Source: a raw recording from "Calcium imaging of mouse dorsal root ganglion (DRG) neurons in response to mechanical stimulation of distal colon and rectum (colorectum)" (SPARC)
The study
The authors keep mouse colorectum, spinal nerves and DRGs connected ex vivo in warm Krebs solution, stimulate the colorectum by distension, mucosal shear and chemicals, and record which DRG neurons respond and where they lie.

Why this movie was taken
It is one of many recordings made to characterise colorectal afferents across thoracolumbar and lumbosacral ganglia. This is the L1 ganglion of a male mouse, 13.5 weeks, saline group. The stimulus, inferred from the file name, is probably stepped distension (15 to 60 mmHg); onset times are not recorded. VGLUT2 sensory neurons express GCaMP6f (brighter when calcium rises); only a small share of them serve the colon. Widefield. Top: fluorescence as deposited, reduced in size. Bottom: same field, aligned, each spot's rise over its baseline relative to its surroundings (black none, white 4%), lightly smoothed; it hides field-wide changes, and movement, focus shifts or debris can light it up; rings or crescents are probably dust. 180 frames, 0 to 29.8 s, one in 10 of 1800 kept, so brief events can be missed. Scale not recorded; the record's stated frame rate does not fit this file. The recording was not chosen for its content and may be uneventful.

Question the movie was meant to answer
Do any neurons in this ganglion change their calcium signal during the recording, and if so which, when and for how long?

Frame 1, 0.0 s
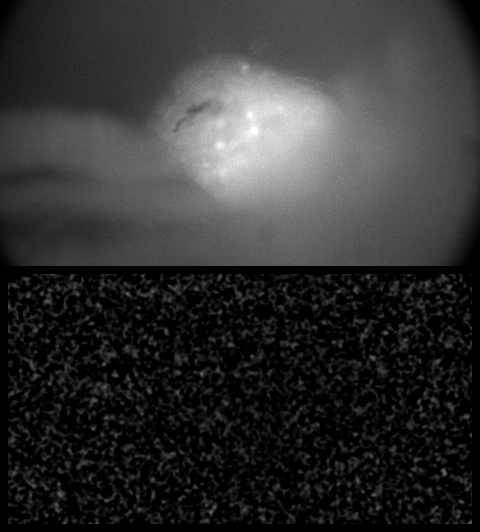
The L1 dorsal root ganglion holds the cell bodies of sensory neurons, each sending one axon branch to the periphery and another to the spinal cord. Here the ganglion is the bright, tapered swelling, continuous with dimmer bundles that are probably nerve or root. Its VGLUT2 neurons express GCaMP6f, so fluorescence reports calcium in their somata. When the colorectal wall is stretched, mechanosensitive endings of colonic afferents should depolarise and fire; spikes that reach the ganglion invade the soma and open voltage-gated calcium channels. From other work, GCaMP6f brightens within tens to hundreds of milliseconds and fades more slowly after firing stops. The probable stepped distension would therefore test which few neurons serve the colon, and at what pressure they are recruited, among many that supply skin, muscle and other viscera.

At the start the ganglion appears quiet. A handful of somata stand out from a diffuse glow of out-of-focus neurons, but steady brightness may reflect strong expression, higher resting calcium or a position near the surface, and does not by itself show firing. The baseline-corrected view has only fine speckle, equally dense outside the ganglion, so no cell has a calcium rise above noise. The dark branching streak on the ganglion is possibly a surface blood vessel.

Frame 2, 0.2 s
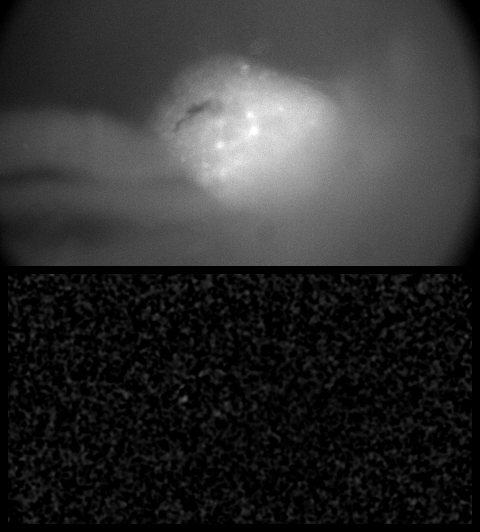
The ganglion's neurons still give no convincing sign of firing. One small patch near the nerve-side edge of the ganglion now rises slightly above the speckle, by about 1% on the display scale, with fainter arcs close by. The arcs lie along the margins of the dark streak, the possible surface vessel, where refocusing of the tissue would swap dark for bright and mimic a calcium rise. The ganglion itself has not measurably shifted since the first frame, so movement of the whole tissue does not readily explain the patch.

The patch is compact and lies just beside the streak, so a soma there may have begun to load calcium, since GCaMP6f can brighten this fast. A neuron that had fired would probably stay bright as a cell-sized spot and fade gradually, so one faint frame cannot decide it. The somata that were conspicuous at the start show no matching rise, so their brightness still reads as resting fluorescence.

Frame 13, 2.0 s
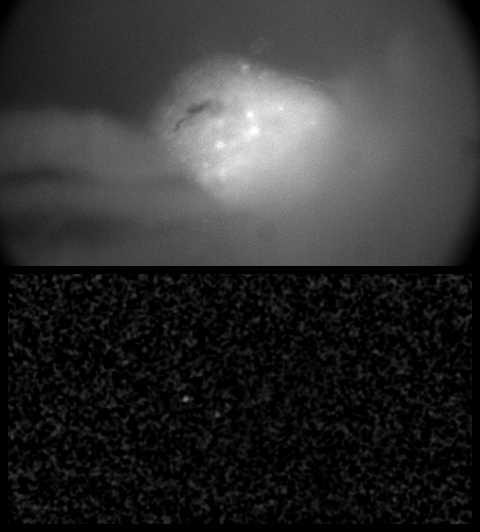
One neuron near the nerve-side edge of the ganglion, beside the dark streak, is firing in short, separate episodes. In the plain fluorescence its soma jumps by about 6 to 8% over its surroundings within one sampling interval, at 0.3 s and again at 1.3 s. Each rise then decays with a time constant near half a second, sinking almost into the speckle by 1.0 s and largely faded by 2.0 s. Calcium probably enters with one or a few spikes, then is cleared and buffered; from other work, single spikes in ganglion somata give resolvable GCaMP6f transients up to about 4 Hz (PMC6513768). The ganglion stays still during both onsets, and the spot returns in the same place without matching flashes along the streak, so movement is an unlikely cause.

A fainter spot deeper in the ganglion, over one of the conspicuous somata, hovers just above noise without a clear transient, so it stays undecided. Without a stimulus time, the active cell could be a colonic afferent or simply spontaneously active; no other soma has clearly responded.

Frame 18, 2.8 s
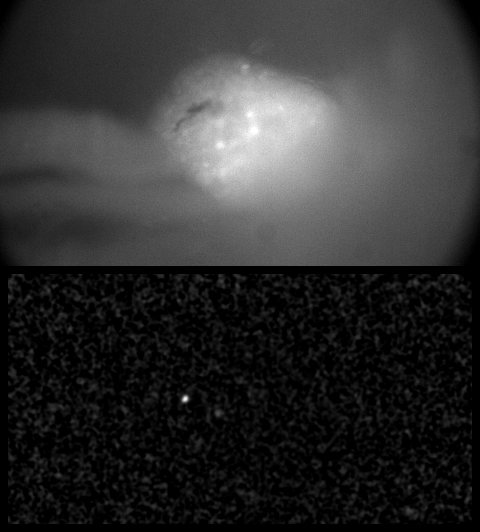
The neuron beside the dark streak has fired again after a pause, loading its soma with calcium for a third time. Its previous signal sinks into the speckle by 2.3 s and is still absent at 2.5 s. Its plain fluorescence then steps up by about 5% between 2.7 and 2.8 s, and the compact spot reaches the top of the 4% scale. This fast rise suits GCaMP6f reporting a brief spike or short burst, and the gap implies that calcium returned close to baseline rather than building up from episode to episode. The recurrence every 1 to 1.5 s could reflect slow spontaneous firing or irregular drive from its ending. Periodic tissue movement is unlikely, because the ganglion drifts only slowly here and makes no step when the soma brightens.

The fainter spot over the deeper conspicuous soma stays just above noise and looks slightly stronger at 2.8 s, without a step of its own. A small focus shift at such a bright cell could give the same weak rise.

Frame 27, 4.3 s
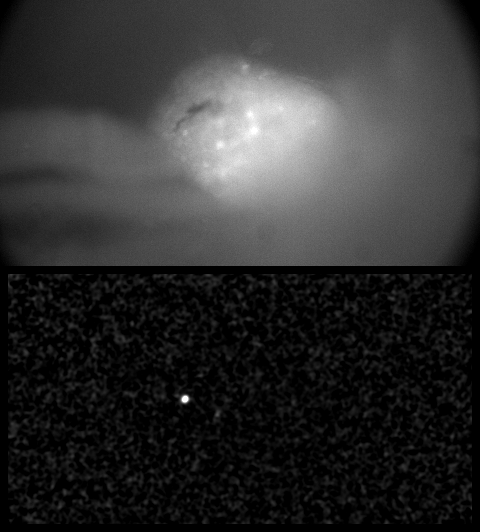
The neuron beside the dark streak has shifted from separate, brief episodes to sustained calcium elevation, probably because it is now firing often enough that each influx begins before the last is cleared. Its soma stays bright in every sampled frame from 2.8 s, dips slightly around 3.3 s, strengthens by 3.7 s, eases a little at 4.0 s and is strongest at 4.3 s. Those ripples would suit spikes or short bursts summing in GCaMP6f's slow decay, but they do not give a spike count, and the display now saturates. The cell also appears as a discrete soma in the plain fluorescence, where it was hardly distinguishable at 2.8 s, which makes real calcium entry more likely than movement.

Stronger drive from a stretched ending could explain this, but so could faster spontaneous firing. The fainter spot deeper in the ganglion stays near noise and has become streaky rather than soma-shaped, which favours slight movement at a bright cell. No other neuron has joined.

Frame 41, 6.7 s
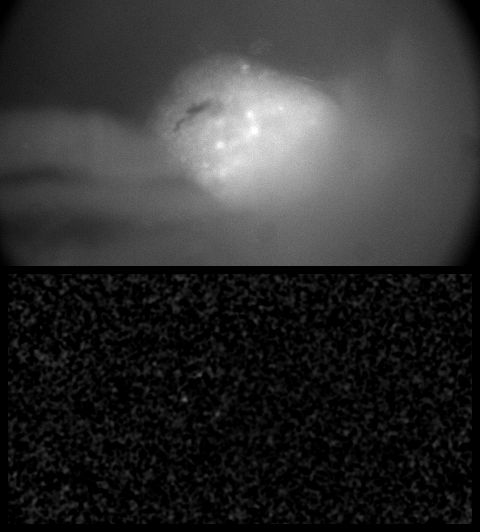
The neuron beside the dark streak has probably stopped firing, or nearly so, and is clearing the calcium it built up. Its soma takes one more load at 4.7 to 4.8 s, when its plain fluorescence reaches this episode's maximum of about 12% over its surroundings. The signal then falls to about 4% by 5.5 s, as if spikes were becoming sparser. A rebound to about 10% at 5.7 to 5.8 s suggests one more spike or short burst, after which the soma dims sharply by 6.3 s and is barely above the speckle at 6.7 s. That last fall, within about a second, suits extrusion and buffering of calcium plus GCaMP6f's own decay with little new influx. The soma has also faded into the surrounding glow in the plain fluorescence, which supports a real calcium change.

The episode of nearly 4 s could be a stretch response that adapted or ended, or a spontaneous burst; without stimulus times the movie cannot separate these. A faint mark along the streak late on coincides with a small tissue shift, the deeper spot remains near noise, and no other neuron has clearly responded.

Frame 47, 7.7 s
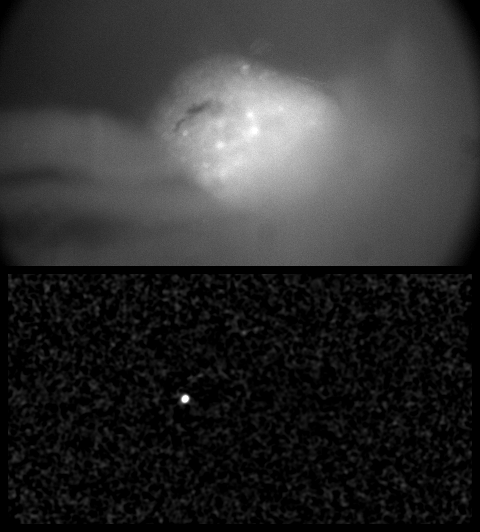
The neuron beside the dark streak has resumed firing after only a brief pause, and calcium is again entering its soma faster than it can be cleared. Its signal is lost in the speckle at 6.8 s, faintly returns at 7.0 s, is bright by 7.2 s and then stays saturated to 7.7 s. The soma also re-emerges from the surrounding glow in the plain fluorescence. A steep rise held for about half a second without decay suits a burst or closely spaced spikes better than a single spike, though saturation hides its true size. The silence I described at 6.7 s was therefore a gap between bouts, so the earlier fall need not mark the end of a stimulus. Irregular bursting or renewed drive from the ending would both fit.

The spot on the deeper soma strengthens weakly around 6.8 to 7.2 s, along with a mark on the streak, then fades while the active neuron stays bright. That shared timing suggests slight movement at those two sites, and it makes movement an unlikely cause of the active neuron's rise. No second neuron has clearly joined.

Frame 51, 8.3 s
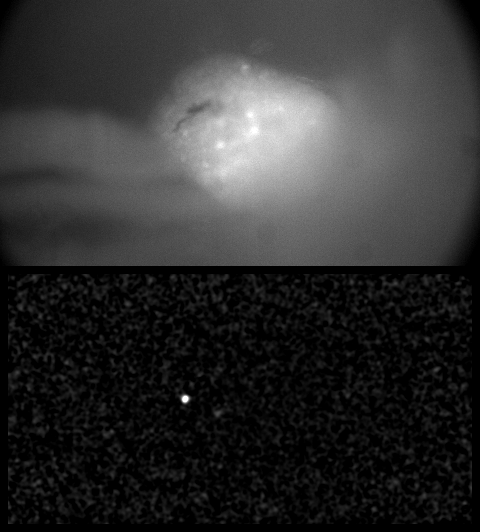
The neuron beside the dark streak has taken in at least one more load of calcium, and by 8.3 s is beginning to clear it. Its soma stays at the top of the display scale in every sampled frame, so this bout has now lasted about a second. The plain fluorescence resolves what the saturated display hides: the signal drops to about 9% over its surroundings at 7.8 s, jumps to about 13% at 8.0 s, and falls back to about 9% by 8.3 s. A further spike or short burst at 8.0 s explains the jump, and the smaller saturated core at 8.3 s suits calcium entry slowing while removal gains.

The spot at the deeper soma returns weakly from 8.0 s and is still present at 8.3 s, when the mark on the streak has mostly faded. The spot is ragged, sits toward one edge of that bright cell and has no sharp onset, and the ganglion shifts slightly at about 8.2 s, so movement remains more likely than firing.

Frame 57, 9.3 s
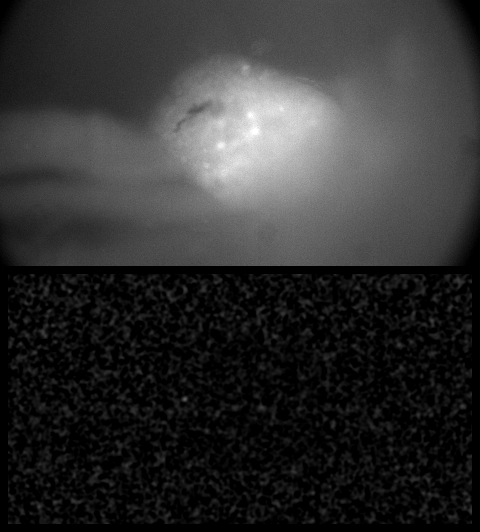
The neuron beside the dark streak has probably stopped firing and is clearing its calcium without interruption. Its soma shrinks out of saturation by about 8.7 s, then dims at every sampled step, leaving only a faint spot above the speckle at 9.3 s. Unlike the rippled decline between 4.7 and 6.3 s, this fall shows no rebound, so there is little sign of new spikes reloading the cell. Once out of saturation, the signal roughly halves in a few tenths of a second, which suits pumps and buffers lowering calcium combined with GCaMP6f's own slow release of it. The slowing I suspected at 8.3 s now looks like the start of this decay. Given the brief gap near 6.8 s, this may again be only a pause between bouts.

The weak spot at the deeper soma lingers to about 9.0 s, then is lost in noise, with no sharp onset to suggest firing. No other neuron has joined.

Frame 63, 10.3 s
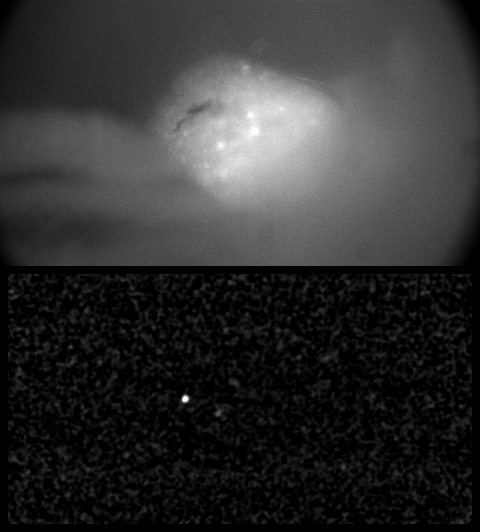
The neuron beside the dark streak has begun another bout, so its decline at 9.3 s was again only a pause. Its soma fades into the speckle by 9.7 s and is silent at 9.8 s, meaning calcium had returned close to baseline. In the plain fluorescence it then steps up by more than 5% over its surroundings between 10.0 and 10.2 s and reaches about 8% at 10.3 s. This rise within one or two sampling intervals, much faster than the preceding decay, suits a spike or burst opening voltage-gated channels. Longer bouts now begin at about 2.8, 7.2 and 10.2 s, too irregular to suggest a strict pacemaker.

The deeper soma's weak, ragged spot returns from 10.0 s, and a fainter mark elsewhere in the ganglion begins slightly earlier, at about 9.7 s. The ganglion as a whole keeps still through this interval, so no bulk tug on the tissue accompanies the bout. Neither the deeper cell nor the mark shows a sharp transient of its own.

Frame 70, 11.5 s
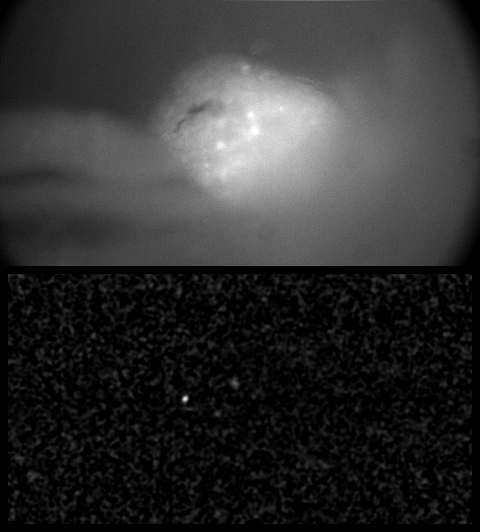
The neuron beside the dark streak has kept this bout going with at least one reload of calcium, and is now beginning to clear it. Its soma dims slightly by 10.7 s, regains a larger saturated core at 11.0 and 11.2 s, then shrinks at 11.3 s and drops just out of saturation by 11.5 s. In the plain fluorescence the reload begins at 10.8 s and lifts the soma from about 4% to about 9% over its surroundings. That recovery suits a second burst or a few closely spaced spikes arriving before the first load was removed. The bout has lasted about 1.3 s so far, and the decline probably means firing has slowed or paused.

The deeper soma's spot weakens, while the separate faint mark becomes clearer and more compact, and persists to 11.5 s. The mark stays in one place while the ganglion keeps still, so it could be a second neuron with a small, slow calcium rise, possibly out of focus. It remains below 2% in the plain fluorescence, well under the active cell, and has no sharp onset, so a local focus change is still possible.

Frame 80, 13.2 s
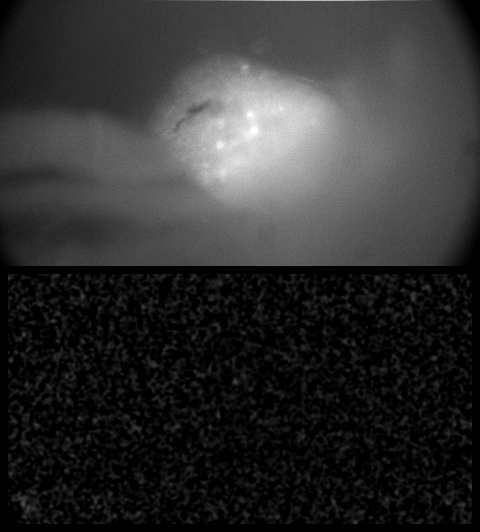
The neuron beside the dark streak has stopped firing and returned its calcium to near baseline. Its soma dims to a modest spot by 11.8 s, is faint at 12.0 s, barely exceeds the speckle at 12.3 s, and is absent from 12.7 to 13.2 s. With no rebound on the way down, little new calcium is entering, so this looks like plain extrusion and buffering after a bout of about two seconds. The silence is already at least as long as the gaps between its earlier bouts, but too short to tell the end of a stimulus from another pause.

The weaker mark deeper in the ganglion outlasts it: still compact at 12.0 s, it stretches at 12.3 s and sinks toward noise by 13.2 s. Its separate, gradual fade slightly favours a small calcium rise in a second, perhaps out-of-focus neuron. The stretched shape and lack of a clear soma keep tissue movement possible.

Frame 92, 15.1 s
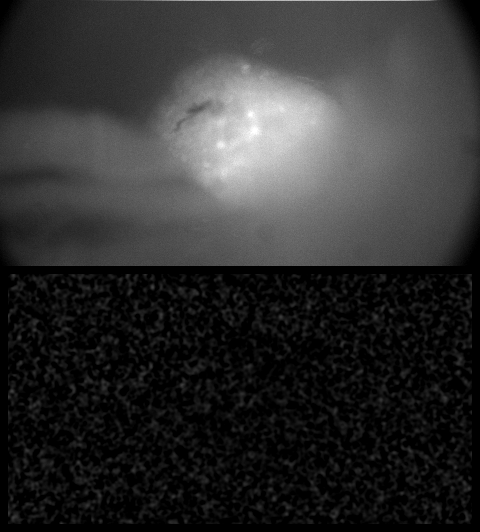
The neuron beside the dark streak has stayed quiet for the whole interval, with no compact spot above the speckle through 15.1 s. Its calcium has been near baseline since about 12.7 s, and this silence of roughly 2.4 s is now longer than any gap between its earlier bouts. Even its brief episodes in the first two seconds raised the soma by 6% or more and took most of a second to fade, so a similar one would have been caught in several sampled frames. It has therefore probably not fired at that level. The cell's drive may have ended or its ending adapted, or a spontaneously bursting neuron may simply be in a longer pause.

From about 13.5 s a faint, thin line follows the streak, still faintly visible at 14.3 s. It lies between two small shifts of the ganglion, at about 13.0 and 14.8 s, and its shape suits slight tissue movement at the possible vessel, not calcium in a soma. The deeper mark has also sunk into noise, so a second responding neuron remains unproven.

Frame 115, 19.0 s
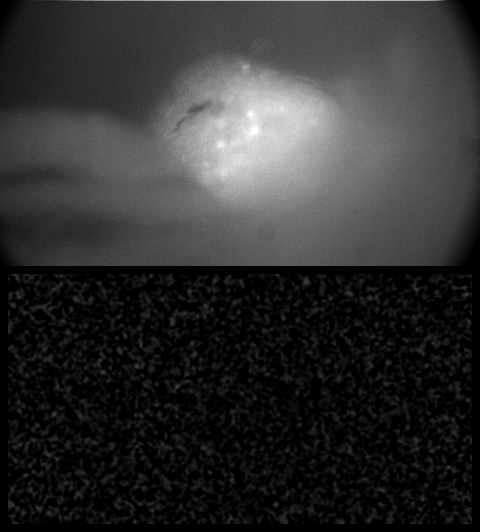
The neuron beside the dark streak has fired once more, briefly, after about six seconds without new calcium entry. Its soma is at baseline at 16.8 s and steps up by about 6% over its surroundings between 17.0 and 17.15 s. It forms a compact spot almost at the top of the 4% scale at 17.3 s. It then dims at each sampled step, with a time constant near 0.4 s, and is close to the speckle by about 18.2 s. The size, fast onset and single smooth decay match the isolated episode at 0.3 s, so one spike or a very short burst probably produced it. The spot lies exactly on the active soma, and the ganglion does not shift or change focus at that moment, so movement is not a likely cause.

Nothing follows it up to 19.0 s, so the cell has not returned to bursting. An isolated event after a long pause shows that it remained excitable and that its drive had weakened without ending for good, as in irregular spontaneous firing or faint residual input from its ending. The deeper soma and its neighbours show no clear calcium rise, so there is still only one convincing active neuron.

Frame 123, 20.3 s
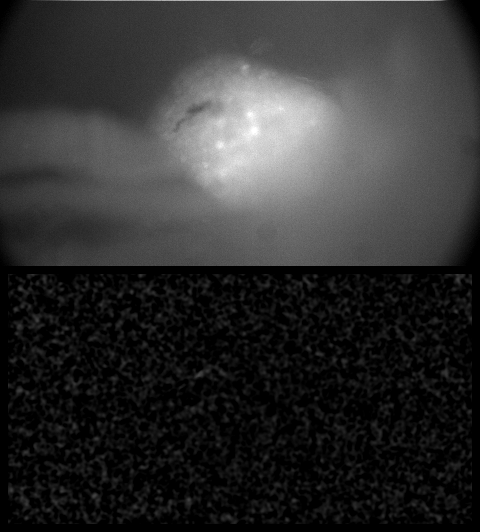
The neuron beside the dark streak remains quiet, with calcium near baseline: no compact spot rises above the speckle at its soma from 19.0 to 20.3 s. About three seconds have passed since its brief episode at 17.2 s, and nothing has built on it. The cell therefore seems to be firing rarely now, compared with its earlier bouts, though this cannot tell a finished stimulus from adaptation or a lull in spontaneous firing.

The only new signal, a weak mark at 20.1 s that is drawn out into a short, bent line by 20.3 s, runs along the upper part of the streak, away from the active cell's position. It follows a small shift and slight blurring of the ganglion from about 19.6 s. A neuron loading calcium should brighten as a rounded soma, so this is more probably the possible vessel moving slightly against the brighter tissue. No other neuron shows a clear calcium rise.

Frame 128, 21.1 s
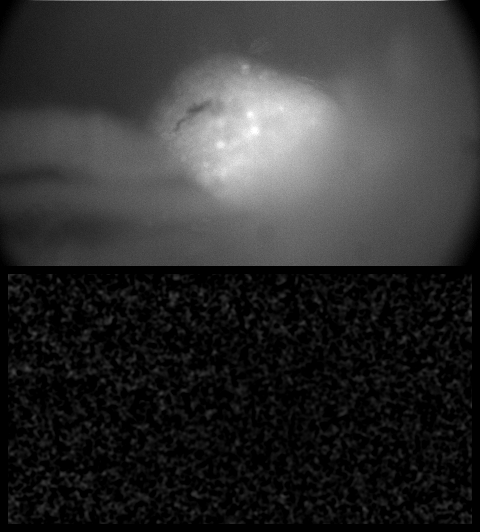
The neuron beside the dark streak stays silent, with no soma-sized calcium rise at its position through 21.1 s. It has been near baseline for about three seconds, since the calcium from its brief episode at 17.2 s was cleared, so whatever drove its early bursts has not returned.

The weak line along the upper part of the streak persists to 21.0 s, becoming thinner and reaching further down the streak from 20.6 s, and is gone by 21.1 s. A soma clearing calcium should dim in place as a rounded spot. A signal that instead redistributes along the streak's edge, and vanishes just as the ganglion shifts again, fits slight tissue movement and strengthens that reading. No other neuron rises above the speckle, and the conspicuous somata keep their resting fluorescence.

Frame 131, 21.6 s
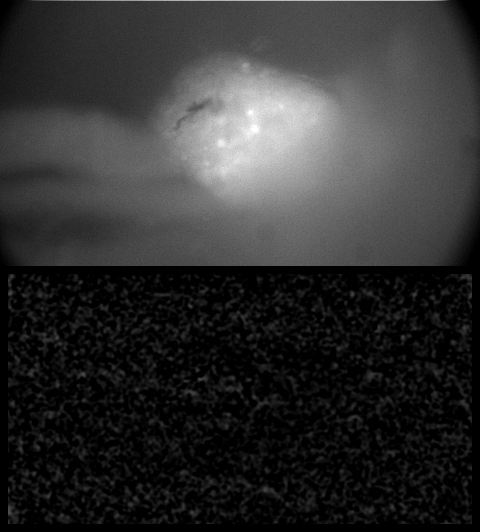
The neuron beside the dark streak stays near its calcium baseline through 21.6 s, more than four seconds after its last brief episode, with no compact, soma-sized rise at its position.

What changes is the tissue. At about 21.3 s the ganglion shifts abruptly, by roughly a quarter of the active soma's width, and holds the new position to 21.6 s. The possible vessel looks darker and more sharply defined, and weak arcs barely above the speckle flank both sides of the streak. Calcium entering one neuron would fill a single rounded soma, whereas paired arcs along a dark edge suit this shift and a slight refocusing. What moved the ganglion is not visible. Fluid flow or a mechanical disturbance could do it; gut contraction is less certain, because a published ganglion preparation of this kind adds nifedipine (PMC6513768), which blocks the L-type channels that smooth muscle contraction depends on. No second neuron has joined.

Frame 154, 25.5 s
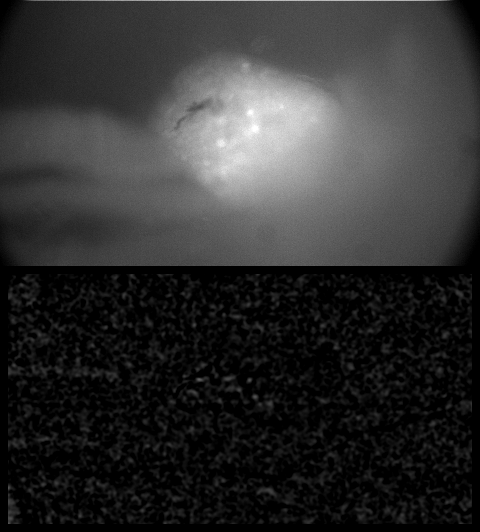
The neuron beside the dark streak has fired briefly once more, about seven seconds after its previous isolated episode. Its soma steps up by about 5% over its surroundings between 24.3 and 24.5 s. It stands out as a compact, rounded spot at 24.5 to 24.6 s, weakens by 24.8 s and is almost back in the speckle by 25.5 s. The fast onset and decay of about half a second match its earlier isolated episodes, so one spike or a very short burst is the likely cause.

The tissue is displaced but steady around this time: the ganglion stays at the position it took at about 21.3 s, with no step when the soma brightens, so movement does not explain the transient. That held offset does explain the thin arcs that persist along the streak, and probably the faint band on the upper edge of the adjoining nerve or root and the weak marks at some conspicuous somata by 25.5 s. These shared signals have no sharp onset of their own, so no second neuron is convincingly active.

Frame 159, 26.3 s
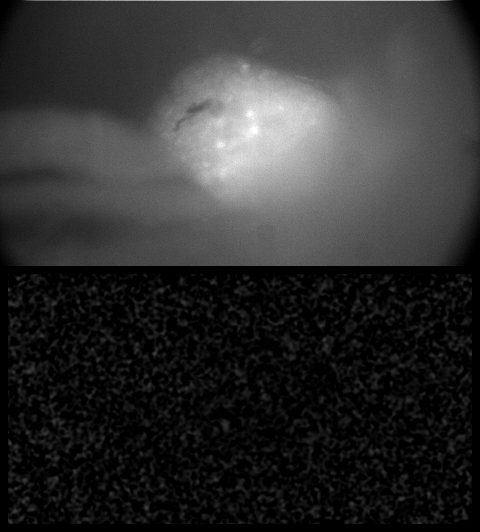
The tissue is probably settling back towards its usual position or focus, while the neuron beside the dark streak stays silent. The arcs along the streak, the band on the edge of the adjoining nerve or root and the weak marks at the conspicuous somata persist together to 25.8 s, weaken by 26.0 s and are gone by 26.1 s, as the ganglion shifts very slightly in the plain fluorescence. Independent neurons would be expected to clear calcium at their own rates, so this shared, rapid loss strengthens the movement reading and argues that those somata had not fired. What moved the tissue is not visible.

As those signals vanish, a small, faint spot appears at 26.1 s among the somata on the ganglion's lower flank, well away from the streak, and is still there at 26.3 s. A second neuron may be starting to load calcium, but the spot barely exceeds the speckle and could be residual movement or noise.

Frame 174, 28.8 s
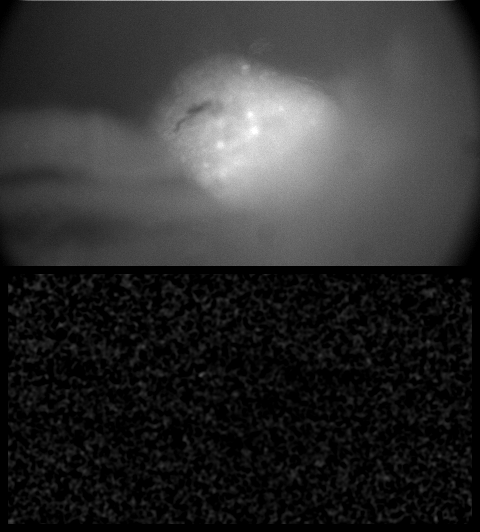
The ganglion has gone back to quiet, and the neuron beside the dark streak shows no soma-sized calcium rise in any sampled frame to 28.8 s. About four seconds have passed since its brief episode at 24.5 s. Its last two isolated episodes were about seven seconds apart, so this silence does not by itself mean that the cell has stopped. Its early bursting has not resumed, and an event like those isolated ones would have lasted long enough to be seen.

The faint spot among the lower-flank somata, which I raised as a possible second neuron, is no longer distinguishable by 26.6 s and does not return. A cell that was starting to load calcium should have brightened or faded gradually as a rounded soma, so noise or residual movement now looks more likely.

At 28.8 s a tiny, weak, elongated mark appears on the streak itself. It is smaller than the active soma and absent at 28.3 s, so slight movement of the possible vessel or noise explains it better than firing.

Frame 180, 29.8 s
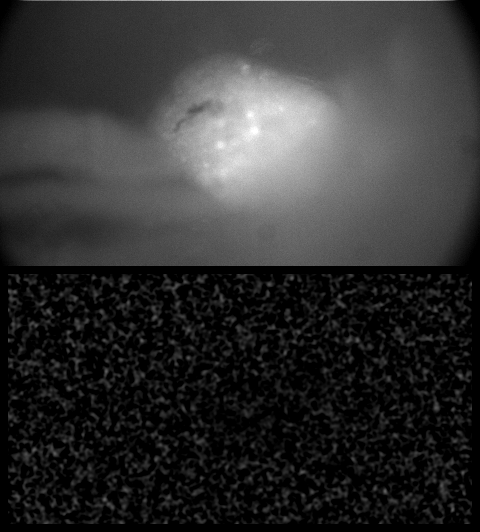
The ganglion ends the recording quiet: the neuron beside the dark streak shows no soma-sized calcium rise in any sampled frame to 29.8 s, about five seconds after its last brief episode. The small mark on the streak fades between 28.8 and 29.3 s without ever becoming soma-shaped, so it does not look like a neuron clearing a calcium load. The speckle strengthens at 29.8 s, but also outside the ganglion, so it is noise in the last frame and not neurons firing together.

Over the whole movie, one neuron is convincingly active: brief episodes at about 0.3 and 1.3 s, three longer bouts from about 2.8, 7.2 and 10.2 s that end by about 12.5 s, and two isolated episodes at 17.2 and 24.5 s. Most L1 neurons in view were therefore silent or below detection, as expected if few serve the stimulated tissue. The pattern of dense activity followed by sparse events would fit an afferent whose stretch ended or whose ending adapted. Irregular spontaneous firing would fit at least as well; without stimulus times, its colonic identity remains unproven.

